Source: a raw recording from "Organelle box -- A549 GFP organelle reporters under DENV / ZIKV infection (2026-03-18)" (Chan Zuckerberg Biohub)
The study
Live human lung adenocarcinoma cells (A549), each well carrying one GFP-tagged organelle marker, were imaged in 3D every 6 h on a spinning-disk confocal, either uninfected or infected with dengue or Zika virus.

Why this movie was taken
It is one of 8 fields of the Zika-infected VPS35 well (D3), from a collection made to compare organelle markers across conditions; nobody chose it for what it shows. Two grey panels show one field. Left: GFP-tagged VPS35 (marker for retromer / endosomes), a maximum projection that may not span the whole cell depth, reduced in size, gamma 0.7, fixed contrast, brightest parts can saturate. Right: label-free phase, one plane. No channel reports which cells are infected, and the predicted nucleus and membrane channels are not shown. 0.353 µm per pixel. Only 4 frames, at 0, 6, 12 and 18 h after the first; filming began a few hours after virus was added (exact time and dose not given). Cells can move, divide or detach unseen between frames. Bleaching, drift and focus are uncorrected. Fields of one well may overlap and are not independent replicates.

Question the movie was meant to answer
Do the VPS35 signal, its distribution, or the cells' shape and number change over 18 h in a Zika-exposed well, and if so, how?

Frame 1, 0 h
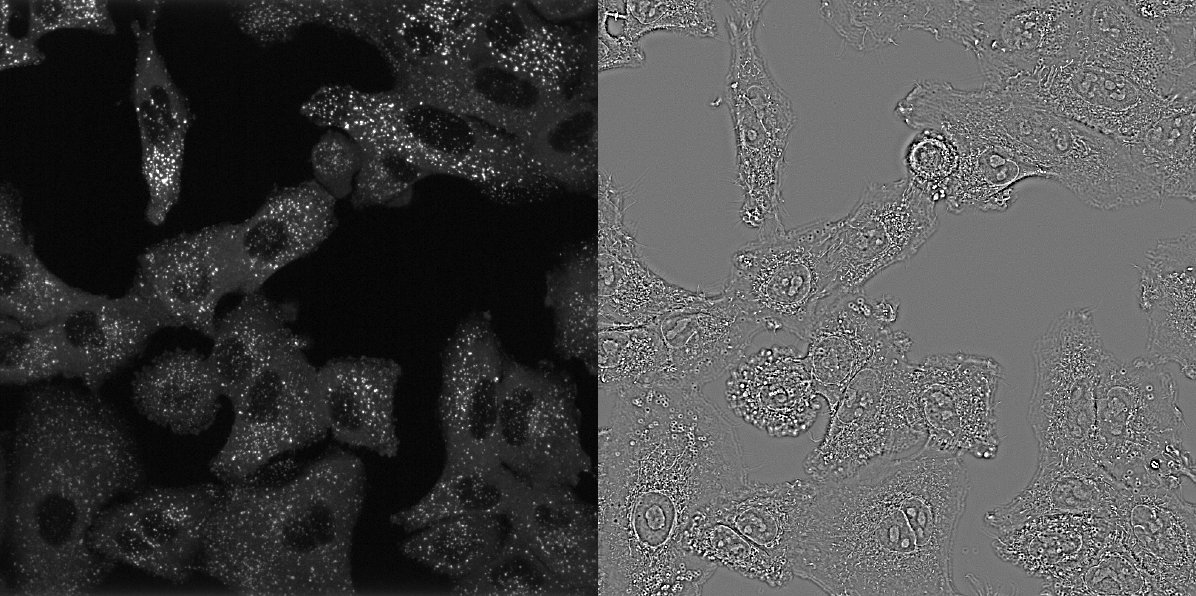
These A549 lung epithelial cells carry GFP on VPS35, the core of the retromer complex. In other work, VPS35 joins VPS26 and VPS29, is recruited from the cytosol to endosomes by Rab7 and sorting nexins, and helps load receptors and transporters into tubules returning to the Golgi or plasma membrane, sparing them from lysosomes. Zika enters through endosomes, fuses there at low pH, then replicates on ER membranes, so infection could disturb this sorting route directly or through later stress and cell death.

At this first time point, a few hours after virus was added, retromer looks largely normal. Most cells are flat and spread in a patchy monolayer with open gaps, and VPS35 marks many discrete puncta over a dim cytosolic haze that leaves nuclei dark, consistent with membrane-bound and soluble pools. Puncta are scattered in the broad cells but crowd to one side of the nucleus in the spindle-shaped cell, and brightness varies between neighbours, probably reflecting expression and cell thickness. Two cells are already rounded, one with a knobbly surface; they could be dividing, poorly attached or dying. Because nothing reports infection, none of this variation can be assigned to Zika, and this frame serves as the baseline.

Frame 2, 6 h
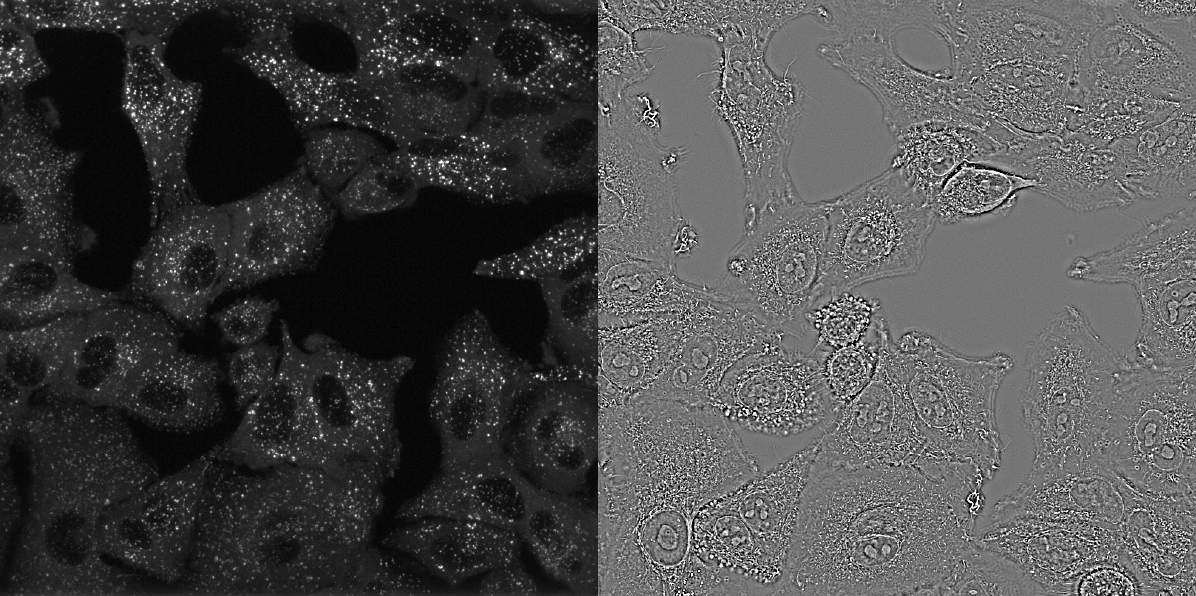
The culture is still growing and spreading, with no sign of retromer collapse. Cells have advanced into the open gaps, raising coverage from about two thirds of the field to nearly four fifths: a broad cell now fills much of the left-hand space, and the spindle-shaped cell, if it is the same one, has widened and reached its neighbours. Its VPS35 puncta, earlier packed beside the nucleus, now lie around the nucleus and along the extension, probably because endosomes redistribute along microtubules as a cell changes shape.

Both cells that were round at 0 h appear to have respread. A granular, spread cell with a clear nucleus occupies the knobbly one's place, which weakens the suggestion that it was dying. The smooth one has flattened beside the neighbour it already had, and that neighbour has itself contracted, so this pair need not be daughters. Two small, rough-surfaced compact cells now sit together where one flat cell lay and could be recent daughters, but no division was captured. At the lower edge of the field a flat cell has given way to a round one with puncta throughout and no clear nuclear void, possibly entering mitosis.

Across the field, VPS35 remains in discrete puncta over a cytosolic haze. Zika could already be replicating without visibly altering this pattern.

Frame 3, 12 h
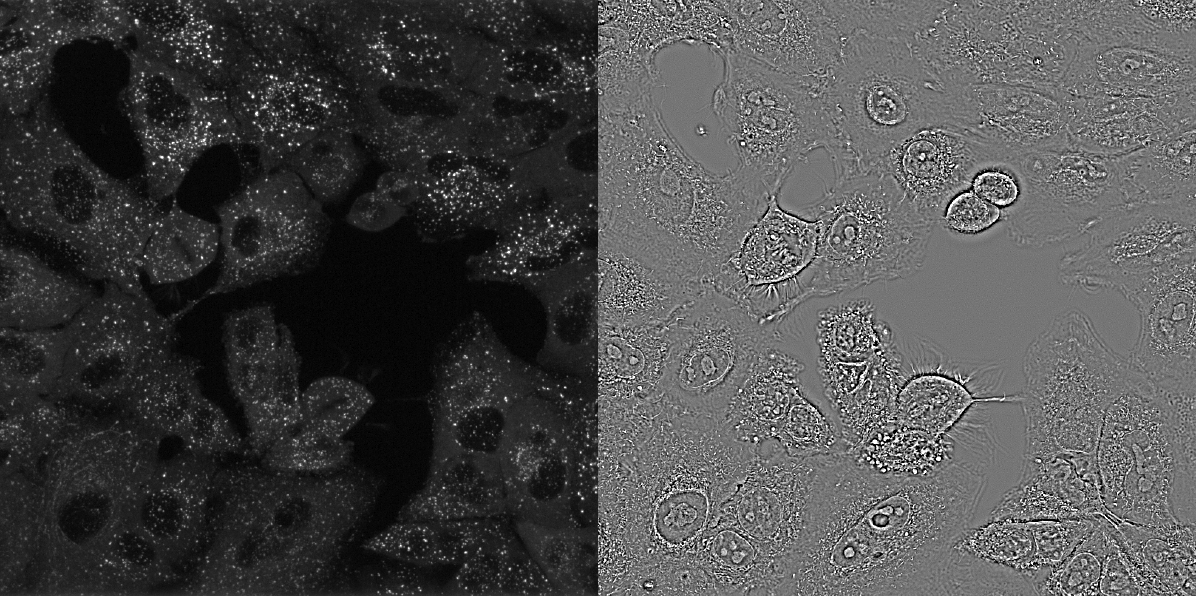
Some cells are still dividing, so the culture shows no general virus-induced block. A cell that was flat with a clear nucleus at 6 h has contracted, leaving retraction fibres on the substrate, and a narrow bar now excludes its cytosolic VPS35 in place of the round nucleus, as expected for chromosomes at a metaphase plate. A contracted cell at the central gap shows a similar, fainter bar and fibres, so it is probably in mitosis too. Puncta are dispersed through both, so retromer-bearing endosomes persist in mitosis, probably to be shared between daughters. In the upper pair, two small, tightly apposed round cells lie where the contracted partner was, probably new daughters.

Retromer has changed form in one large cell, recognisable by its halo-ringed nucleus. Its VPS35, punctate at 0 and 6 h, now also traces fine curved lines that sweep around the nucleus. These could be elongated endosomal tubules, since retromer coats tubular carriers (PMC7990337), or VPS35 lying along cytoskeletal fibres. Zika is reported to reorganise microtubules and intermediate filaments into cages near the nucleus (PMC11891074), but nothing marks this cell as infected.

Other interphase cells keep discrete puncta, though bright ones are about a tenth sparser per cell area than at 0 h. The cells beside the central mitosis have rough, knobbly surfaces, which may be early blebbing or incomplete spreading.

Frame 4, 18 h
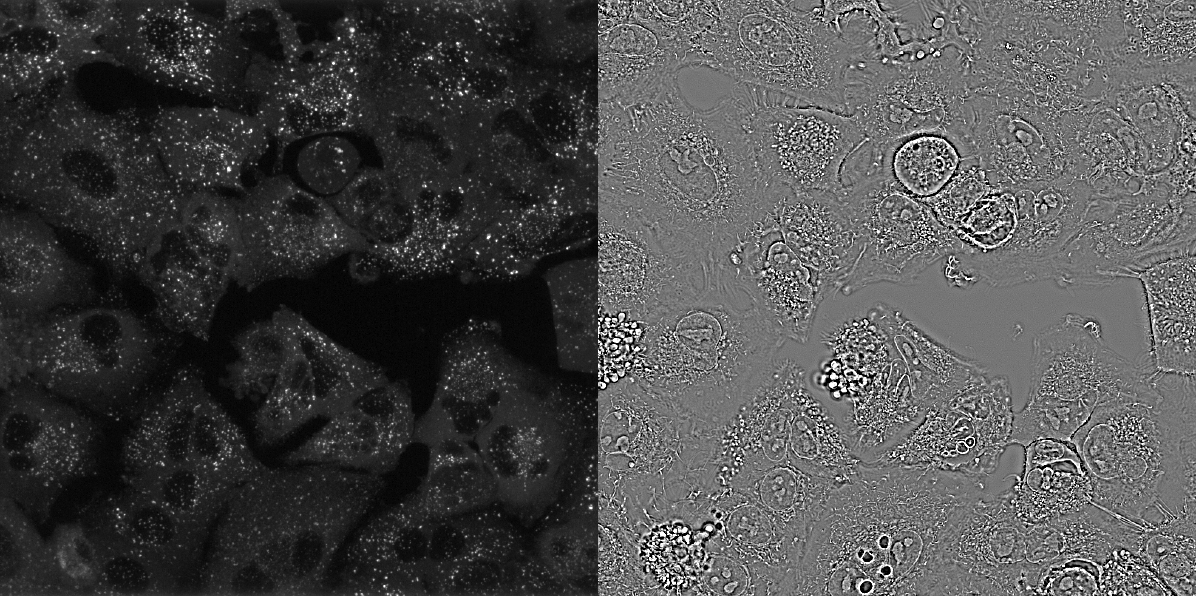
The culture now shows damage alongside continued division. Where the first metaphase cell stood, VPS35 puncta form two groups on either side of a lobed, VPS35-free area, consistent with two daughters that inherited and re-clustered endosomes, although only one nuclear outline is sharp in phase. Flattened cells with closely spaced nuclei occupy the site of the second.

Surface roughness seen earlier has progressed to large round blebs on cells at the central gap, left edge and lower left. The central one stands where a knobbly cell lay; its blebs hold dim, mostly diffuse VPS35, suggesting cytosol pushed out by cortical contraction, as in apoptosis. The lower-left one has diffuse, bright VPS35 and lies close to where the cell with VPS35 filaments was, but whether it is that cell was not captured. A rounded cell in the upper monolayer, where a flat cell with a nucleus lay at 12 h, keeps only a few large VPS35 clumps; mitotic rounding is as possible as death. Clear vacuoles, some 3-4 µm across, have appeared in two spread cells, one lying between the nuclei of a binucleate cell. Zika induces ER-derived vacuoles in other cells (PMC6971992), but their origin here is unknown.

Most spread cells retain discrete puncta, so retromer has not collapsed. Bright puncta per cell area have fallen by about a fifth since 0 h, against 2-5% in three uninfected fields, so bleaching alone is a weaker explanation. With one well per condition and no infection reporter, neither this nor the damage can be assigned to Zika.

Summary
VPS35 is the core of retromer, which is known from other work to assemble on endosomes and rescue receptors and transporters from lysosomes. In these A549 cells it keeps two apparent pools, bright puncta (probably endosomal) and a cytosolic haze excluded from nuclei. At 0 h, flat cells with scattered or one-sided puncta surrounded open gaps. By 6 h they had spread into those gaps, and both cells that had been round appeared to have flattened. At 12 h two contracted cells held by retraction fibres showed VPS35-excluding bars, consistent with metaphase plates, two apposed round cells were probably daughters, and one large cell carried VPS35 in fine curved lines. By 18 h, regrouped puncta and closely spaced nuclei where the bars had stood suggested that both divisions finished. The monolayer had closed most gaps, but several cells were heavily blebbed, one was rounded with few VPS35 clumps, and some spread cells contained vacuoles. Most interphase cells kept discrete puncta throughout.

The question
The movie answers partly. Coverage rose from about two thirds to about nine tenths of the field, and division is strongly suggested, though cells were not counted and also moved through the field. Three uninfected fields of another well also filled in, so this growth is not special to the Zika well. VPS35 distribution changes with spreading, mitosis and rounding, with no culture-wide loss of puncta. Bright puncta per cell area did fall by about 21% here and 17-19% in two more Zika fields, against 2-5% in the uninfected fields. The haze dimmed similarly in both (roughly 9-18%), which bleaching or thinning could explain; the extra loss of bright puncta is harder to explain that way, but it compares one well with one well. Large blebs are most evident at 18 h and look more extensive than in the uninfected fields, which also contain rounded cells and an occasional small blebbed one. Whether Zika caused any of this is not answered, because infected cells are unmarked. In other work, low-dose Zika left the confluence of wild-type A549 cells unaffected over six days (PMC7349056), so early death here need not be viral.

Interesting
1. One large cell with puncta at 0 and 6 h shows curved VPS35 lines around its nucleus at 12 h. They could be endosomal tubules or VPS35 along cytoskeletal fibres, which Zika can rearrange into perinuclear cages (PMC11891074). I am confident of the lines, not of their cause; they were seen in one frame only, and a blebbed cell lay near that place at 18 h. Tubulin, vimentin and sorting-nexin markers with viral staining would test this.

2. Blebbing may be reversible. The knobbly cell at 0 h seems to have respread by 6 h, so I hold the apoptotic reading of the 18 h blebs less firmly; cells leaving mitosis also bleb. Confidence is low. Imaging every few minutes with a caspase reporter and DNA dye would separate these.

3. Clear vacuoles appear by 18 h between the nuclei of a binucleate cell and in a cell by the central gap. They could be swollen endosomes, macropinosomes or Zika-induced ER vacuoles. Small refractile bodies also occur in uninfected cells, so counting is needed. ER and late-endosome markers with viral envelope staining would test this.

4. The rounded cell at 18 h has few VPS35 clumps and is ringed by neighbours across a dark space. Endosomes may have coalesced or retromer left membranes; mitosis, death or early engulfment are alternatives. Confidence is low. Full-depth stacks with DNA, membrane, VPS26 and endosome markers could decide.

